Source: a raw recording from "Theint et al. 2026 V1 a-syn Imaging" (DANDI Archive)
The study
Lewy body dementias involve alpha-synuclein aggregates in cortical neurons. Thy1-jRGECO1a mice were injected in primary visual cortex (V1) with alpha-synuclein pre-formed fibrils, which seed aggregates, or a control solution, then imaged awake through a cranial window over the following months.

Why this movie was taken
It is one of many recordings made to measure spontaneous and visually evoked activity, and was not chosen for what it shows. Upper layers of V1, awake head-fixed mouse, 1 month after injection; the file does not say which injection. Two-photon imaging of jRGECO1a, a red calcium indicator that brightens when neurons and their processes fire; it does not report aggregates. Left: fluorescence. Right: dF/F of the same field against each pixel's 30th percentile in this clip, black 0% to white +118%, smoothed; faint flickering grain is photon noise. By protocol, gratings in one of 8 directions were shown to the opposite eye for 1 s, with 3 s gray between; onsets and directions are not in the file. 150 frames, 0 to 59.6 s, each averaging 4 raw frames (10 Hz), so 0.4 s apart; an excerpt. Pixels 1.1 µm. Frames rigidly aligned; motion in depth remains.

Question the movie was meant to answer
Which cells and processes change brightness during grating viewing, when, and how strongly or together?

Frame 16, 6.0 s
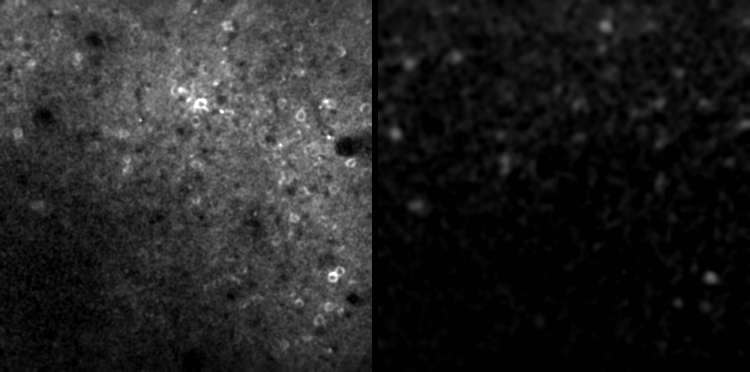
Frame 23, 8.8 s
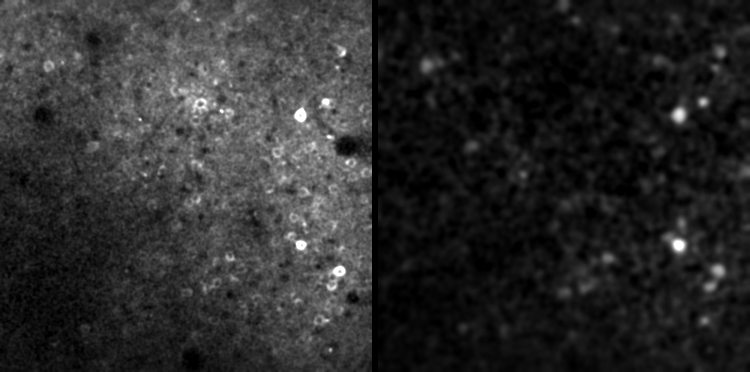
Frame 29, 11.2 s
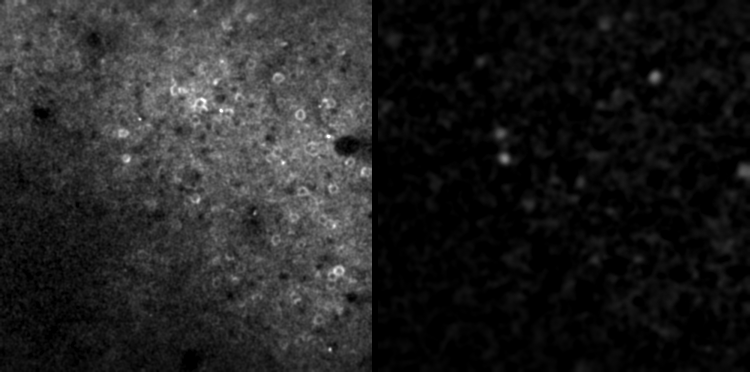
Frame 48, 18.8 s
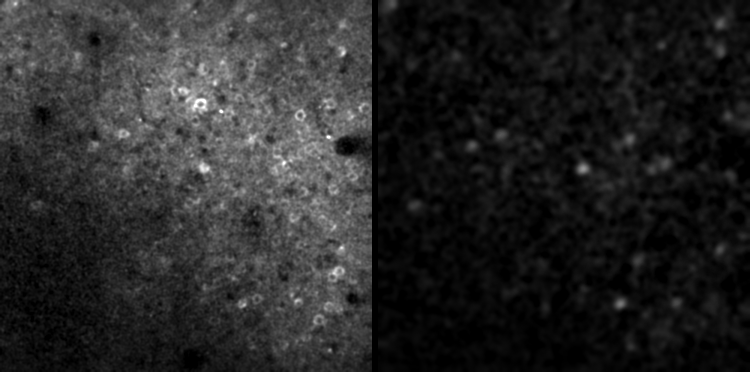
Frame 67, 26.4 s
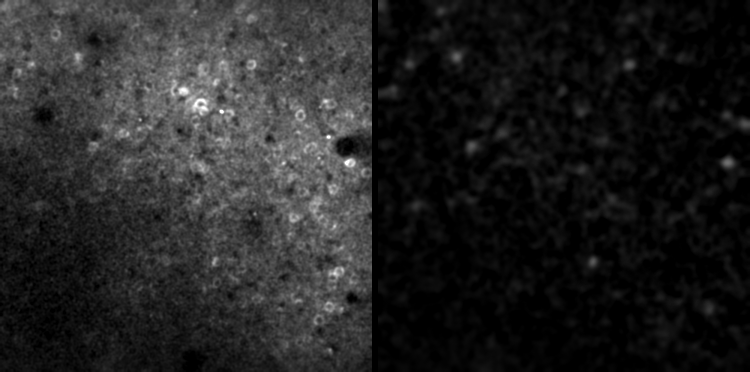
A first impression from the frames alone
Neurons that answer two or three stimuli do so 12 s (three cycles) apart, so the hidden direction order may be recoverable from the activity. Seen, matching cells by position: one soma beside the small vessel fires at 4.8 s and in the pair at 16.8 s. Its neighbour fires in the rounds at 16.8, 28.8 (strongest) and 40.8 s. The neuron below the large vessel is strong at 24.8 and 36.8 s, with a weaker response at 45.6 s, which is 12 s before its strong round of 56.8-57.6 s. The uppermost neuron of the first ensemble is strong at 32.8 s and moderate at 45.6 s. All these spacings are about three cycles. Inference: if each step in a fixed order turned the grating by 135° (or its mirror), three cycles would be one 45° step. These cells would then have ordinary tuning curves with a central peak and weaker flanks. Opposite directions would fall four cycles apart. The notes treat direction order as unrecoverable. The cells were picked by eye, so chance is a live explanation.

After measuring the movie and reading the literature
Hidden grating order can be read from neurons
In this one recording, 62 of 72 tuned visual-cortex neurons gave their weaker answers mostly 12 or 20 seconds from their strongest one, as expected if eight drift directions were shown in one repeating order turning by 135 degrees each time; the stimulus log needed to prove that order is not available.

A neuron in primary visual cortex answers one drift direction best, directions 45° away less, and often the opposite one a little. If directions come in a fixed repeating order, the time between a cell's strong and weak answers shows which presentations were neighbours. The first reader saw four cells with extra responses 12 s (three cycles) away and guessed a 135° step. The decisive test, the stimulus log, is not in the file, and the source paper could not be opened.

The named responses are there, with a few exceptions. In 173 automatic ROIs the pattern recurs at 32 s (0.44) and at 12, 20 and 44 s (0.15-0.17), but not at 4, 8, 16, 24, 28, 36 or 40 s. That is modulo-8 structure, not a 12 s rhythm.

Without the named cells, lag 3 remains the only positive class, and the every-third-cycle ring ranks first of 2520 orders, overall and in each pass alone. In 41 of 51 cells the second-best stimulus lies 3 or 5 cycles away. With preferred position taken from one pass and read in the other, flanks win in 62 of 72 cells; the curve is 0.48, 0.19/0.15, 0.03, 0.01 and 0.05 from 0° to 180°.

Against: three of eight links are weak. Disjoint halves of the cells both choose this ring in 68% of splits, falling to 26% one frame-step later. The opposite-direction bump, in 43 of 72 cells, depends on the window. An earlier window gave 57% bootstrap support, and one badly baselined held-out test was null.

The 3-month movie of the same mouse repeats it only in part: flanks win in 38 of 50 cells, but pass 1 alone ranks the ring 881, bootstraps rank it first in 20%, and there is no opposite bump. Two grating movies from other mice are untestable. In two spontaneous movies flanks win in 19 of 48 and 11 of 27 cells.

Processing could not easily make this. Averaging 4 frames puts exactly 10 frames in a cycle, identically for every lag. Rigid alignment and whole-field dimming act on all cells together, and were reduced by surround and frame-median subtraction. The excerpt does limit the data to 15 presentations, under two passes. Spontaneous movies processed identically lack it.

Seen: the ring of response similarity. Inferred: that it is direction in 45° steps, about 85% for this recording; an irregular order close to it is about 10%. Circular V1 population structure is known. What is left as new is the likely order in one recording, up to rotation and mirror. It says nothing about alpha-synuclein.

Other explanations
1. Chance from hand-picked cells: about 1%. AGAINST: persists in 154 ROIs without them, in each pass, and held out in 62 of 72 cells.
2. A 12 s arousal or behavioural rhythm: about 2%. AGAINST: no peak at 24 or 36 s, but peaks at 20, 32, 44 s. Running and pupil are not in the file, so not tested directly.
3. Averaging, alignment, neuropil, depth motion or duplicate ROIs: about 2%. FOR: whole-field brightness dips. AGAINST: see full report; spontaneous movies processed identically lack it.
4. A fixed order with unequal steps, close to this ring: about 10%. FOR: 3 weak links; at some windows another order wins. AGAINST: next-best order scores 0.096 against 0.143.
5. Sequential 45° steps: under 1%. AGAINST: lag 1 is the most negative class; that ring ranks 2443 of 2520.

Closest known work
Nearest: PMC10959658 (opened by passages). Mouse V1 population responses to rotated gratings form a circle from which angle can be recovered; same principle. Differs: known random angles and thousands of cells; it does not recover an unrecorded presentation order. Left as new: only the likely order in this deposit.
PMC7092962 (opened by passages): mouse V1 tuning has bandwidth about 32-43° with a response to the opposite direction; similar shape. Differs: known stimuli, and a larger opposite response in superficial layers than seen here.
PMC6181368 (opened by passages): Thy1-jRGECO1a L2/3 cells in V1 are tuned to 8 grating directions. Differs: anaesthetised, directions known.
PMC8397766 (not opened; abstract): grating responses stable across sessions.
No paper found on a 135° sequence or on reading an unrecorded grating order from activity.

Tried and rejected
Matching cells between the 1- and 3-month movies: only 16-55 loose pairs, 3 of them tuned; no cyclic shift beat shuffle; uninformative.
First held-out curves were spoiled by dividing by near-zero responses and by a baseline window containing the response; redone in checks.
The per-cell shuffle gave z up to 3.2 in a spontaneous movie, so small z values were not counted as replication.
At one arbitrary phase a spontaneous movie ranked the ring 50 of 2520, without 32 s recurrence; so a moderately high rank alone is not evidence.
rec_16235913: an early z about 2 vanished after removing each cell's 4 s average.

